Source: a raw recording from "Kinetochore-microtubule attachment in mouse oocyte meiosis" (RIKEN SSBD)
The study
The authors ask how the stability of attachments between kinetochores and spindle microtubules is controlled in time and space during meiosis I in mouse oocytes, including the roles of kinases and of the phosphatase PP2A.

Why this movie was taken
It is one of a set of recordings of oocytes expressing different PP2A regulatory subunits (B55, B56 or PR72), each fused to three mEGFPs. Here the subunit is B55, according to the folder name. No drug or other treatment is stated. Left panel: confocal fluorescence, a maximum projection of 17 planes 1.5 µm apart, with the B55 fusion in green and H2B-mCherry (chromosomes) in magenta. Kinetochores and microtubules have no marker of their own. Right panel: transmitted light, middle plane only. The field is 30 µm wide, so the whole oocyte is not seen. 57 frames, about 15 min apart, 0 to 839.2 min; the stage at time 0 is not recorded. Three frames are missing and black. Whole-field jumps are probably re-centring. Images are smoothed, with fixed contrast per channel, so weak green may be mostly background; bleaching is uncorrected. The projection hides depth.

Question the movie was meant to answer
Where is the B55 fusion relative to the chromosomes, and does this change over the recording?

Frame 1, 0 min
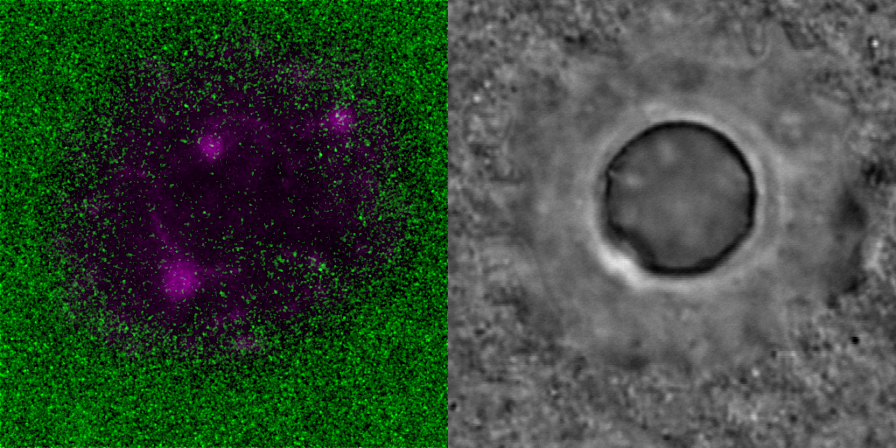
This is a mouse oocyte still arrested in prophase of meiosis I, with its large nucleus, the germinal vesicle, intact. In such oocytes, high cAMP keeps Cdk1 activity low. When the arrest is released, Cdk1 rises, the envelope breaks down, chromosomes condense and a spindle assembles. Kinetochores then gradually form stable microtubule attachments before homologues separate. Kinases such as Aurora B/C destabilise attachments, and phosphatases oppose them. PP2A's regulatory subunit determines where the enzyme acts, so this recording asks whether B55 ever gathers at chromosomes, where it could influence attachment directly.

For now B55 is mostly cytoplasmic: its grainy signal surrounds the nucleus and drops sharply inside it, which suggests that the closed envelope keeps the fusion out. The low signal makes its absolute level uncertain, since some could be cytoplasmic autofluorescence. Sparse grains over the chromatin look like noise, with no convincing enrichment there.

H2B marks decondensed chromatin, with faint strands and a few bright foci, probably chromocentres of clustered pericentromeric heterochromatin. Two lie at the edge of the nucleolus, the smooth sphere about 10 µm wide in transmitted light, which itself has little H2B. No individual chromosomes are resolved, as expected before condensation.

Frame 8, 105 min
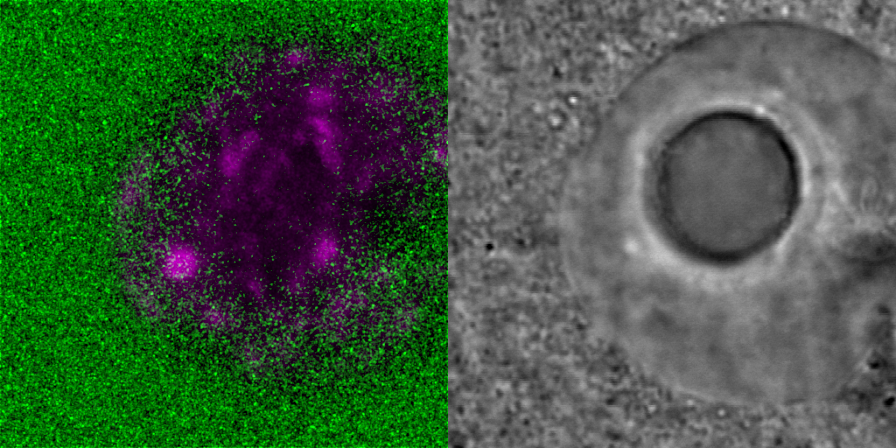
The oocyte is still in prophase arrest, or has not yet completed its exit: the germinal vesicle is intact at 105 min, with a smooth, continuous outline about 26 µm across and its nucleolus still round. Envelope breakdown often follows release from arrest within an hour or two, so Cdk1 activity is probably still below the level that dismantles the envelope and nucleolus. The release time is unknown, so this need not be a delay.

B55 remains mainly cytoplasmic and drops sharply at the nuclear border, so the barrier still holds. Its cytoplasmic signal rises by about 40% from 0 to 75 min and then levels off, perhaps because the oocyte is still making the fusion, although a change in imaging depth could contribute. Scattered grains over the nucleus vary without a trend and mark no chromatin focus.

The chromatin has rearranged, with H2B now in several brighter patches and short streaks around the nucleolus as well as separate foci. This could be early condensation, but nuclear rotation or a shift in the imaged depth could also explain it, and no individual chromosomes are resolved. The sharper envelope probably reflects a plane nearer the nuclear equator.

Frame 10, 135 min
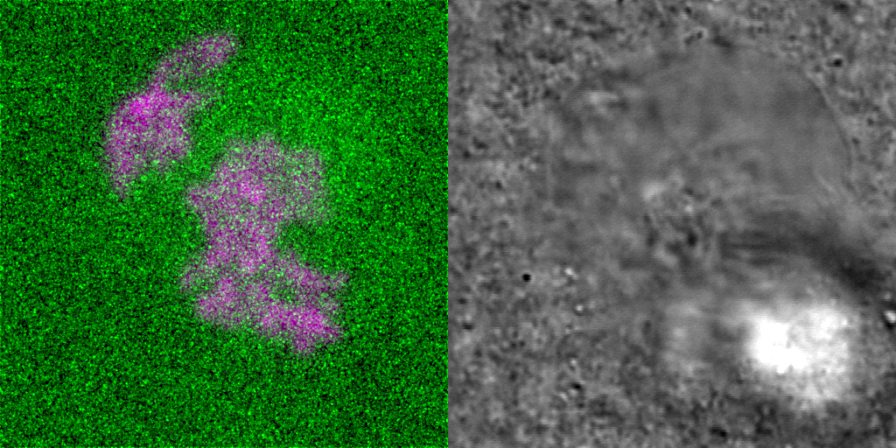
The oocyte has left prophase arrest: the germinal vesicle breaks down between 120 and 135 min, probably because Cdk1 activity has crossed the level that disassembles lamina, pores and nucleolus. At 120 min the envelope and round nucleolus were still intact, yet chromatin was already gathering into denser patches, which supports early condensation over mere rotation. By 135 min the nucleolus has gone and only a thin arc of the nuclear border remains, either envelope remnant or the edge of a zone organelles have not yet invaded.

B55 now fills the former nucleus, so exclusion depended on the barrier. At 120 min its signal inside the nucleus was already about 28% of the cytoplasmic level, the highest so far, which hints that the barrier began to leak before it visibly broke, though imaging depth could also do this. By 135 B55 is clearly brightest inside the old nuclear space, up to about 1.5 times its surroundings, but beside the chromatin and not on it. It may briefly gather there, or fewer organelles may occupy that space. Access is not activity: in other cells, Greatwall signalling inhibits PP2A-B55 at M-phase entry.

H2B now marks two compact, sharply bounded masses, and the nucleoplasmic haze is gone, probably as soluble H2B disperses. Individual bivalents are still unresolved.

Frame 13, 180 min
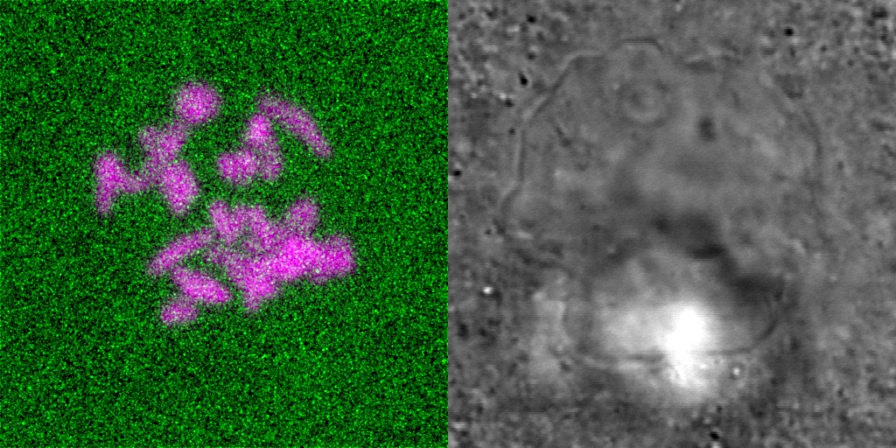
The oocyte is in early prometaphase I, resolving its condensed chromatin into bivalents, the paired homologues. Condensin-driven compaction under rising Cdk1 activity is the probable cause. H2B marks lumpy masses at 150 min, mostly separate bodies by 165, and brighter, sharper rods, balls and branched shapes at 180. Overlap prevents counting the expected 20. They remain scattered over about 17 µm with no belt or plate, so microtubules have not visibly aligned them. An unmarked spindle may already be forming.

A smooth, organelle-poor zone persists around them. Its folded outline is more extensive than the arc at 135 min, which favours leftover nuclear membrane, although a shifted plane or simply the organelle border is possible.

B55 is now even across cytoplasm and chromosome region, with no chromosomal enrichment. The bright patch of 135 min has sunk to noise level by 150, with at most a weak trace around the bivalents at 165, although the clear zone persists. This weakens my organelle-exclusion explanation. Two other B55 oocytes of this set also brighten briefly around the chromosomes just after breakdown, so a short-lived gathering in the former nuclear space is probably real; its cause and function are unknown.

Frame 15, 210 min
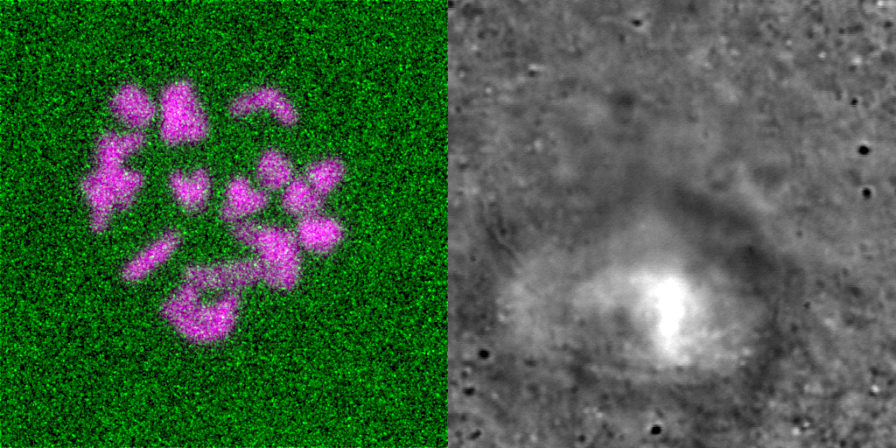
The oocyte is still in early prometaphase I, and its bivalents are separating from one another rather than lining up. The densest H2B cluster persists at 195 min but has opened into several distinct bodies by 210. A few bivalents that can be tentatively followed shift by only a micrometre or two relative to each other. In other mouse oocytes, a microtubule ball at this stage pushes chromosomes towards its surface, helped by kinesin on their arms. The more open centre here fits that, but a projection cannot show a shell, and continued compaction could also separate them. They still span about 17 µm, with no belt or plate. One arm-like rod is now bent, perhaps by microtubule forces or simply by rotation.

The folded outline fades at 195 min and is largely lost at 210. This fits envelope remnants dispersing, although a focus shift could also hide them.

B55 remains even around the bivalents, with no chromosomal or kinetochore-like foci, so any local pool is below detection here.

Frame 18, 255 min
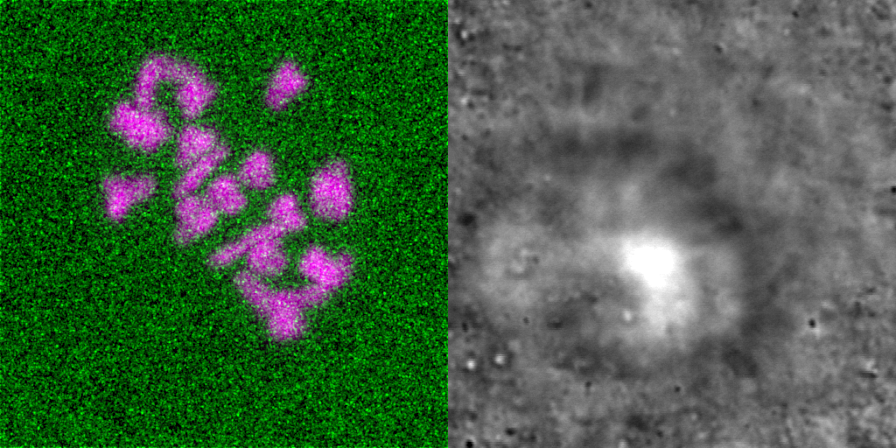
The oocyte's bivalents are moving from scattered prometaphase towards an organised arrangement, probably because an unmarked spindle is becoming bipolar and carrying them to its middle. They are still dispersed at 225 min, but by 255, about two hours after envelope breakdown, most lie in a loose oblique band about 20 µm long, with a few outliers to either side. The 240 min frame is missing, so the pace is uncertain.

In other mouse oocytes, chromosomes form a ring-like prometaphase belt before proper biorientation, and this band could be such a belt seen edge-on. Rotation of a flattened chromosome group could mimic it. Two rods lie roughly across the band, along the presumed spindle axis, but a rod already pointed that way at 210, so this does not demonstrate tension or stable attachment.

B55 remains even through band and cytoplasm, without chromosomal or kinetochore-like foci, so this rearrangement occurs without detectable B55 recruitment.

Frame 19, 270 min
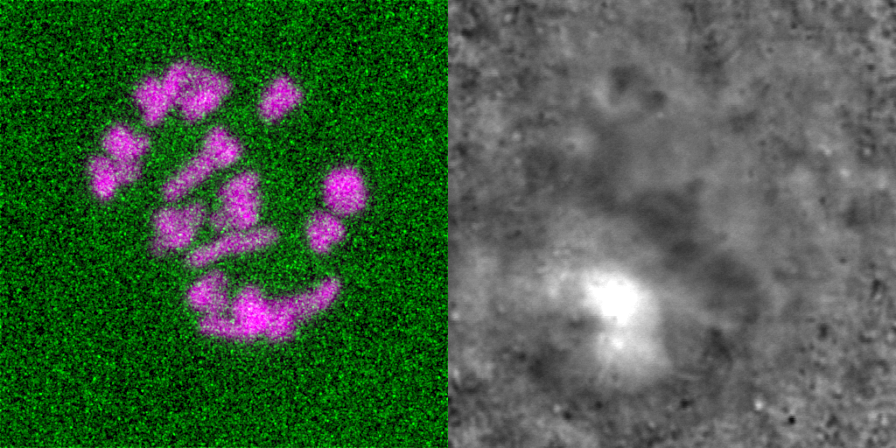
The oocyte is still in prometaphase I, and its bivalents are rearranging rather than settling into a plate. The oblique band at 255 min has opened by 270 into a broad, incomplete ring about 19 µm across, with bivalents around the rim, several more inside on one side and a clear gap on the other. A belt tilting towards the viewer would look like this, as would bivalents spreading over the surface of a microtubule ball, and the projection cannot separate the two. My edge-on belt reading at 255 therefore remains tentative, and that band was not a lasting alignment.

Two inner bivalents now form long, nearly parallel rods of 6 to 7 µm. Microtubules probably pull on them along a shared axis, but with kinetochores unmarked, tension and stable biorientation cannot be shown. The unlabelled view resolves no spindle.

B55 stays even, including in the ring's open gap, with no chromosomal foci, so the bivalents move without detectable B55 recruitment.

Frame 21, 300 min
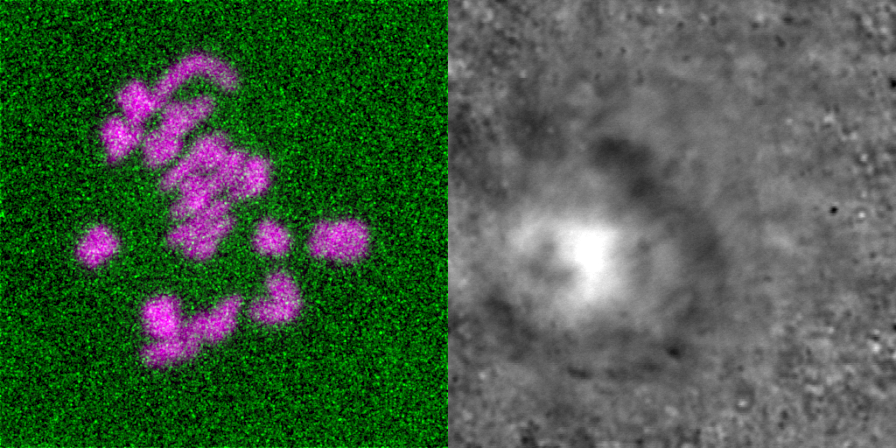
The oocyte is still in prometaphase I, and its chromosomes are becoming partly ordered, probably by a spindle turning bipolar. Bivalents from one side of the 270 min ring and its interior draw together by 285, and at 300, nearly three hours after envelope breakdown, they form a crowded oblique band. Several of its rods lie roughly parallel and across it. More share this direction than at 270, which strengthens the idea of a common pulling axis, although projection overlap and crowding could exaggerate it.

Alignment is far from complete: single bivalents sit to either side of the band, and a loose arc remains beyond its end. The outliers probably lack balanced attachments, since in other mouse oocytes these are made and corrected over hours.

Transmitted light does not yet reveal the spindle. The bright rounded zone that overlaps the chromosomes has been in view since 75 min, when the nucleus was still intact, and has drifted past them. It is therefore something separate, probably out of focus, and not microtubules.

B55 remains even, and the grains over chromosomes look like noise, so this ordering involves no detectable recruitment.

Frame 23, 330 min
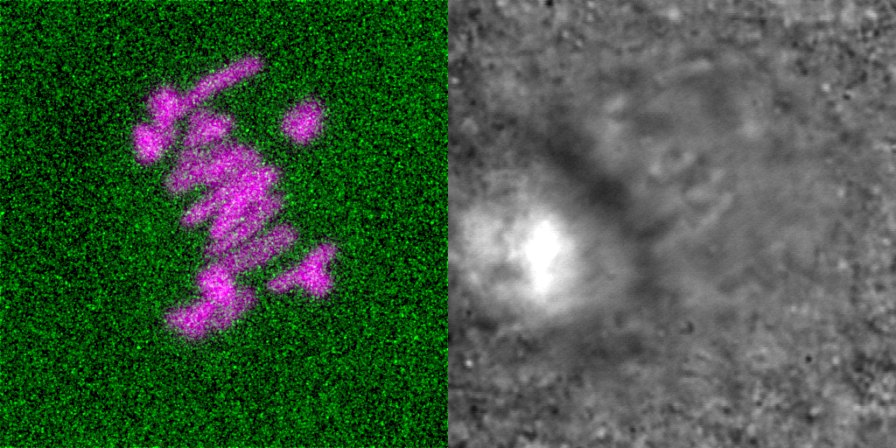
The oocyte is still in prometaphase I, but its bivalents now show the clearest order so far, probably because a bipolar spindle is pulling them along one axis. The crowded band keeps its general orientation through 315 min, unlike the short-lived band at 255. By 330, over three hours after envelope breakdown, several central bivalents lie as parallel rods across it. This strengthens the shared-axis reading, although stretched shape alone cannot establish correct biorientation.

Congression is uneven. The isolated bivalent on one flank at 300 and 315 is no longer separate at 330, so it has probably joined the band, though 15-minute gaps prevent tracking it. One bivalent remains well away on the other flank, and others lie outside the central stack, probably with unbalanced attachments.

The bright body has drifted clear of the band, and transmitted light now shows a smoother region with fine streaks over and beside the chromosomes. This may be the organelle-poor spindle, but fibres and membranes cannot be told apart.

B55 remains diffuse, without chromosomal or kinetochore-like foci.

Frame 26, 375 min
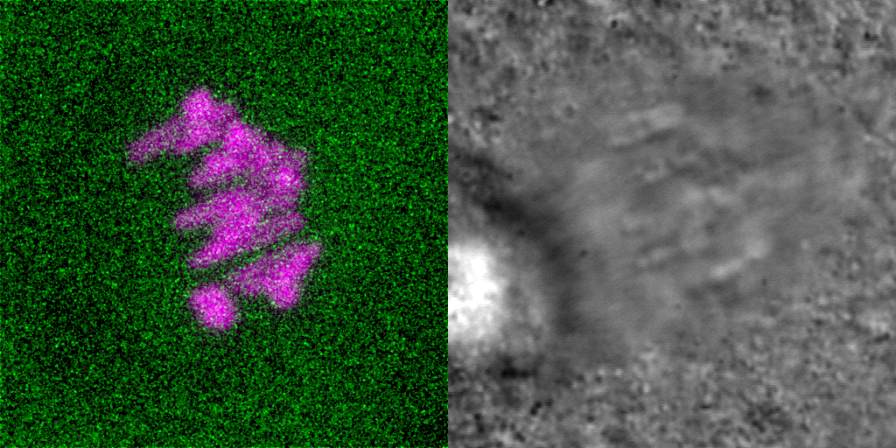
The oocyte is nearing metaphase I alignment, with its bivalents congressing into a compact band, probably as more kinetochores gain balanced pulls from both poles. The flank outlier at 330 min is probably the rod pointing toward the band at 345, and by 360 no bivalent lies apart. At 375, about four hours after envelope breakdown, the band is roughly 17 µm long, with many bivalents stretched in parallel across it. A compact one sits at one end, perhaps seen end-on or not yet under tension. The ragged edges show alignment is incomplete, and stretching alone does not prove correct attachment.

Transmitted light now shows a smooth zone about 20 µm long, with the chromosomes near its middle and streaks along the bivalents' axis. It is probably the organelle-excluding spindle. Some streaks match H2B-marked bivalents, so they need not be fibres.

B55 remains diffuse, so congression proceeds without detectable recruitment.

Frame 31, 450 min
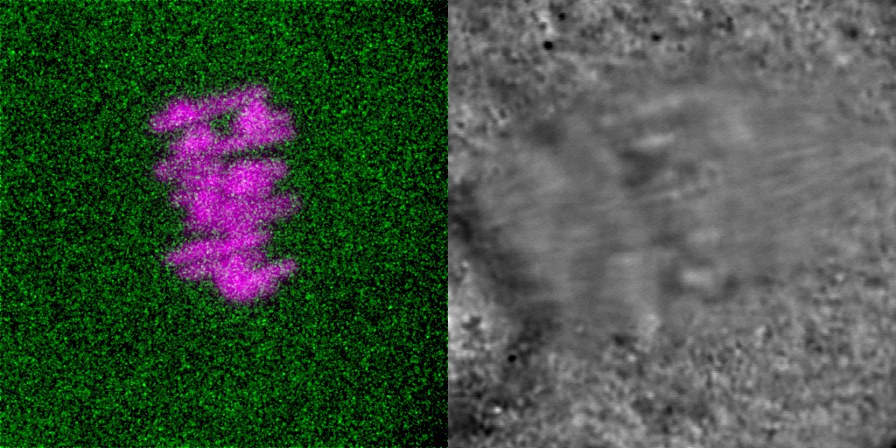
The oocyte has reached a nearly metaphase I arrangement, probably because more bivalents are pulled evenly towards both poles. The compact bivalent still apart at 405 min is absorbed into the end of the band by 435, and the rod protruding on the opposite end becomes less prominent. At 450, over five hours after envelope breakdown, the plate is about 15 µm long and 10 µm wide, with its long axis square to the spindle. Its edges remain ragged, as expected for stretched bivalents, and no homologues have visibly separated.

From 390 min, transmitted light shows fine streaks running well beyond the chromosomes, and by 450 they converge towards one pole. They are therefore probably microtubule bundles, which resolves my doubt at 375.

B55 is still diffuse over the spindle, but about 15% lower over the densest part of the plate than just around it, probably because packed chromatin leaves it less room. This is the opposite of recruitment. Its overall signal near the chromosomes has roughly halved since 135 min, through bleaching, greater depth or real loss. It also dims along the field's margin beyond that pole from about 420 min, perhaps because spindle migration is bringing the oocyte's edge into view, though re-centring or uneven illumination could also explain this.

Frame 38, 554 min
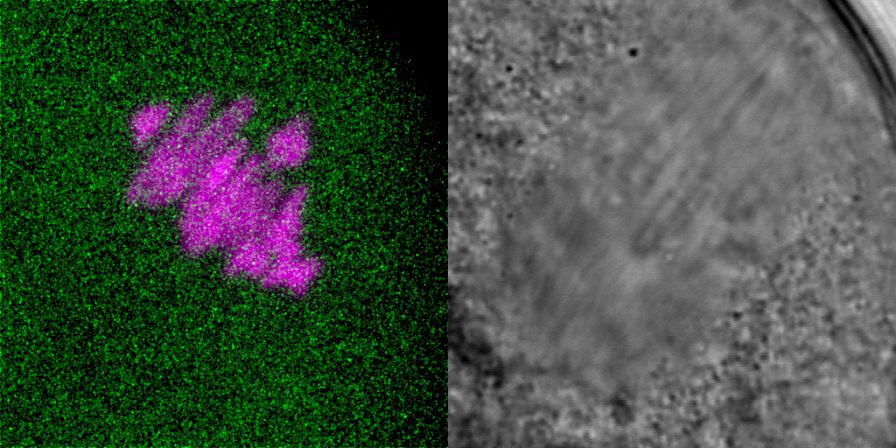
The oocyte is still in metaphase I, about seven hours after envelope breakdown, with its spindle now near the cortex. The cell edge enters view by 480 min, and at 554 the spindle's streaks run almost to it, about 16 µm from the plate's centre. In other mouse oocytes, actin drives this migration, which makes the later division asymmetric. The streaks and stretched bivalents swing together by roughly 40°, mostly after 510. The visible edge shifts in the same direction, but only by about 15°, so rolling of the whole oocyte could account for part of the swing and the spindle probably turns within it.

The bivalents remain stretched along the axis, and no homologue sets separate. One compact bivalent stands off towards the cortical pole at 510, rejoins the band at 524 and is apart again at 554, so its pulls are probably unbalanced.

B55 stays diffuse, without chromosomal enrichment. Its signal falls to nearly nothing outside the oocyte, so it comes from the cell, though autofluorescence could contribute. The dimming I noted from 420 min was therefore probably the approaching edge.

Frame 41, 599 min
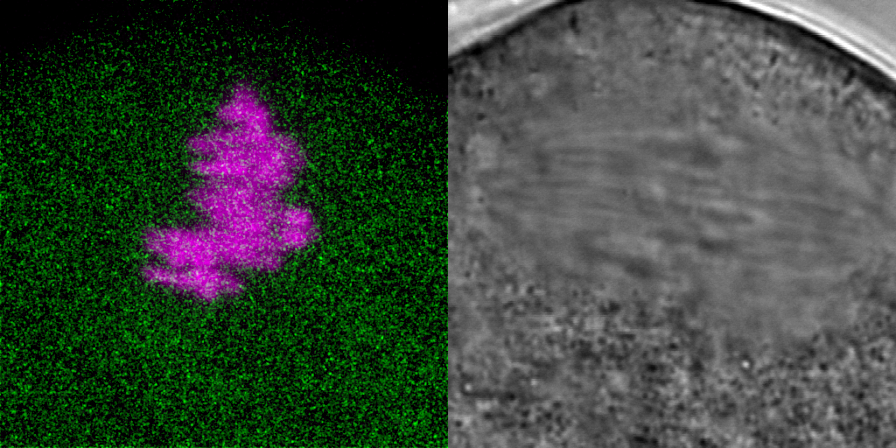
The oocyte is still in metaphase I, nearly eight hours after envelope breakdown, but its spindle is turning: the microtubule streaks and stretched bivalents swing together through roughly 115° from 554 min, by tens of degrees in every interval. The visible cell edge turns by only about 60°, so the spindle goes from pointing obliquely at this cortex to lying almost parallel to it. Part of the swing may thus be the whole oocyte rolling, but about half is movement of the spindle relative to the cortex, with any roll out of the plane hidden. Actin-driven flow or uneven cortical pulling could turn a spindle that is not firmly anchored.

The spindle stays bipolar, at least 27 µm long at 599 and reaching the field's margin, with the plate square to its axis, so attachments hold through the rotation. Alignment remains ragged: the compact bivalent towards one pole protrudes at 569, is closer in by 584, and other bivalents then stick out. No homologue sets separate.

B55 remains diffuse over the spindle, a little lower over the densest chromosomes, and dims near the curved cortex, so the turning involves no visible recruitment.

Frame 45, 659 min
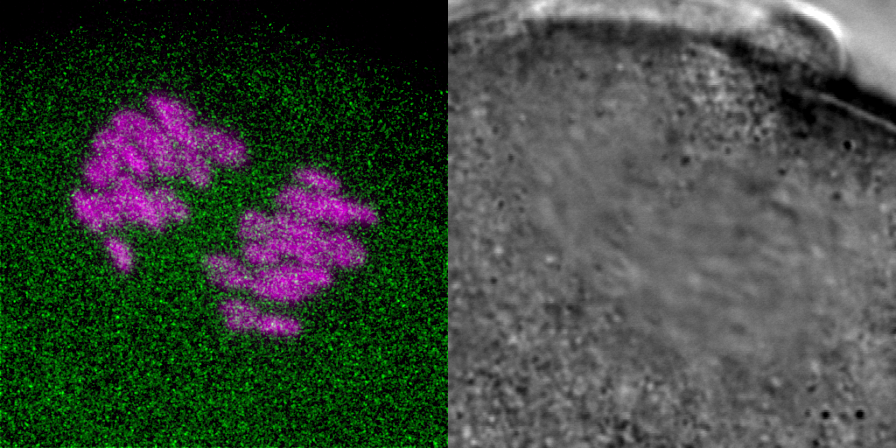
The oocyte has entered anaphase I, about nine hours after envelope breakdown: its homologues part between 644 and 659 min. The anaphase-promoting complex (APC/C) has probably triggered cyclin B and securin destruction, freeing separase to cleave cohesin along chromosome arms, while centromeric cohesin should keep sister chromatids paired.

Until then the spindle only rocks, without another large turn. Two compact bivalents stand off towards one pole at 614, probably with unbalanced pulls; they are back against the plate by 629, and none is isolated at 644. Release follows within 15 minutes, which fits checkpoint silencing but does not prove it waited for them.

The two H2B-marked sets now lie about 11 µm apart, without an obvious bridge. A small separate body trails off the end of one set; whether it is a small chromosome or a lone chromatid is unclear. The cortex has flattened and bulges locally, probably through actomyosin contraction, but no polar body has formed.

B55 is brighter between the parting sets than in the cytoplasm, by about a fifth compared with deeper cytoplasm and a third at the same distance from the cortex, while the chromosomes themselves stay below the gap. Two other B55 oocytes of this set brighten between their sets in anaphase too, so this is probably real. The organelle-poor spindle midzone may simply leave B55 more room, or B55 may gather there. In sea star oocytes PP2A-B55 becomes active again between the two divisions (PMC8370769), but this signal does not report activity.

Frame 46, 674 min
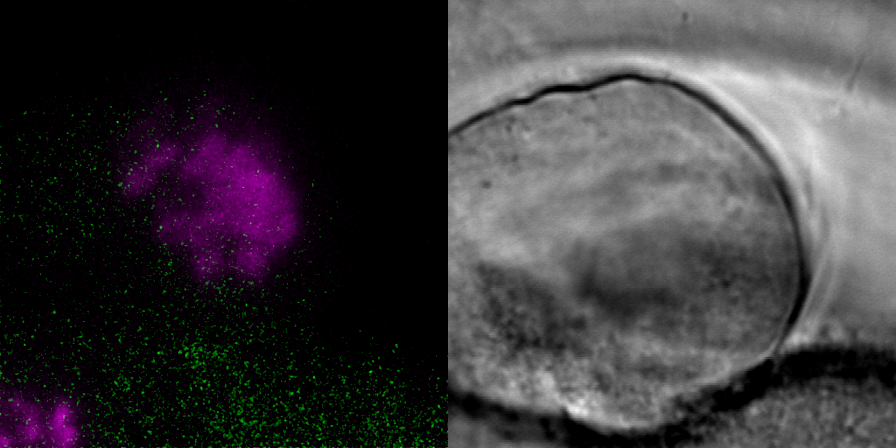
The oocyte is extruding its first polar body, about 30 minutes or less after homologues began to part. A rounded lobe roughly 23 µm across now bulges from the cell, set off by a cleft and holding one H2B-marked homologue set. The other set lies about 19 µm away or more, cut off by the field edge and probably on the oocyte side. In other mouse oocytes, falling Cdk1 activity triggers actin assembly that drives the anaphase spindle into the cortex and makes it protrude before the furrow closes (PMC6168559); that probably happens here, but whether the neck has closed is unclear.

The segregation axis, roughly parallel to the cortex at 659 min, now points outward, so the spindle probably turned as the cortex bulged around one end. The re-centred view could account for some of the apparent change. The fate of the small trailing chromatin body cannot be followed.

B55 is very faint in the polar body, whose H2B-marked set is dim and blurred. It has also dropped several-fold around the oocyte's own, sharper set, so the change of view and depth must explain much of the loss, and unequal partitioning cannot be judged. A few clustered grains near the lobe's base are too weak to call a pool.

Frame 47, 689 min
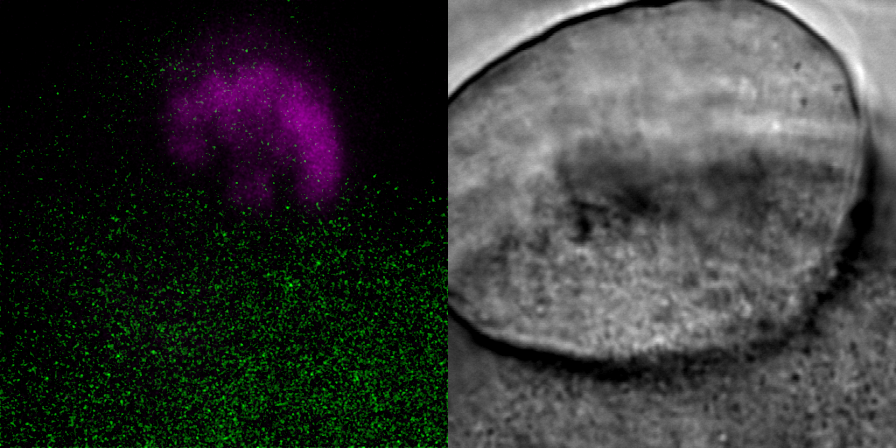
The oocyte is still in the polar body extrusion phase: the lobe remains well rounded 15 minutes on, now at least 27 µm by 25 µm, with a continuous dark border where it meets the oocyte. That border probably reflects a deepening cleavage furrow, but the lobe may simply have tilted over the oocyte, which would also make it look larger. Neck closure cannot be confirmed.

The polar body's H2B-marked set now forms a clearer arch about 12 µm across, open towards the oocyte. Chromosomes gathering around the spindle pole could make this curve, as could a tilted view of a ring. The oocyte's own set has left the field, so separation cannot be measured.

B55 fades gradually towards the lobe's outer part, without a step at its border. This favours depth and overlying oocyte cytoplasm as the main cause. A truly lower content remains possible, because in two other B55 oocytes of this set the polar body also gives much less signal than the oocyte, in one of them with its chromosomes in sharp focus. The clustered grains at 674 min have no counterpart, so they were probably noise, and the chromatin shows no enrichment.

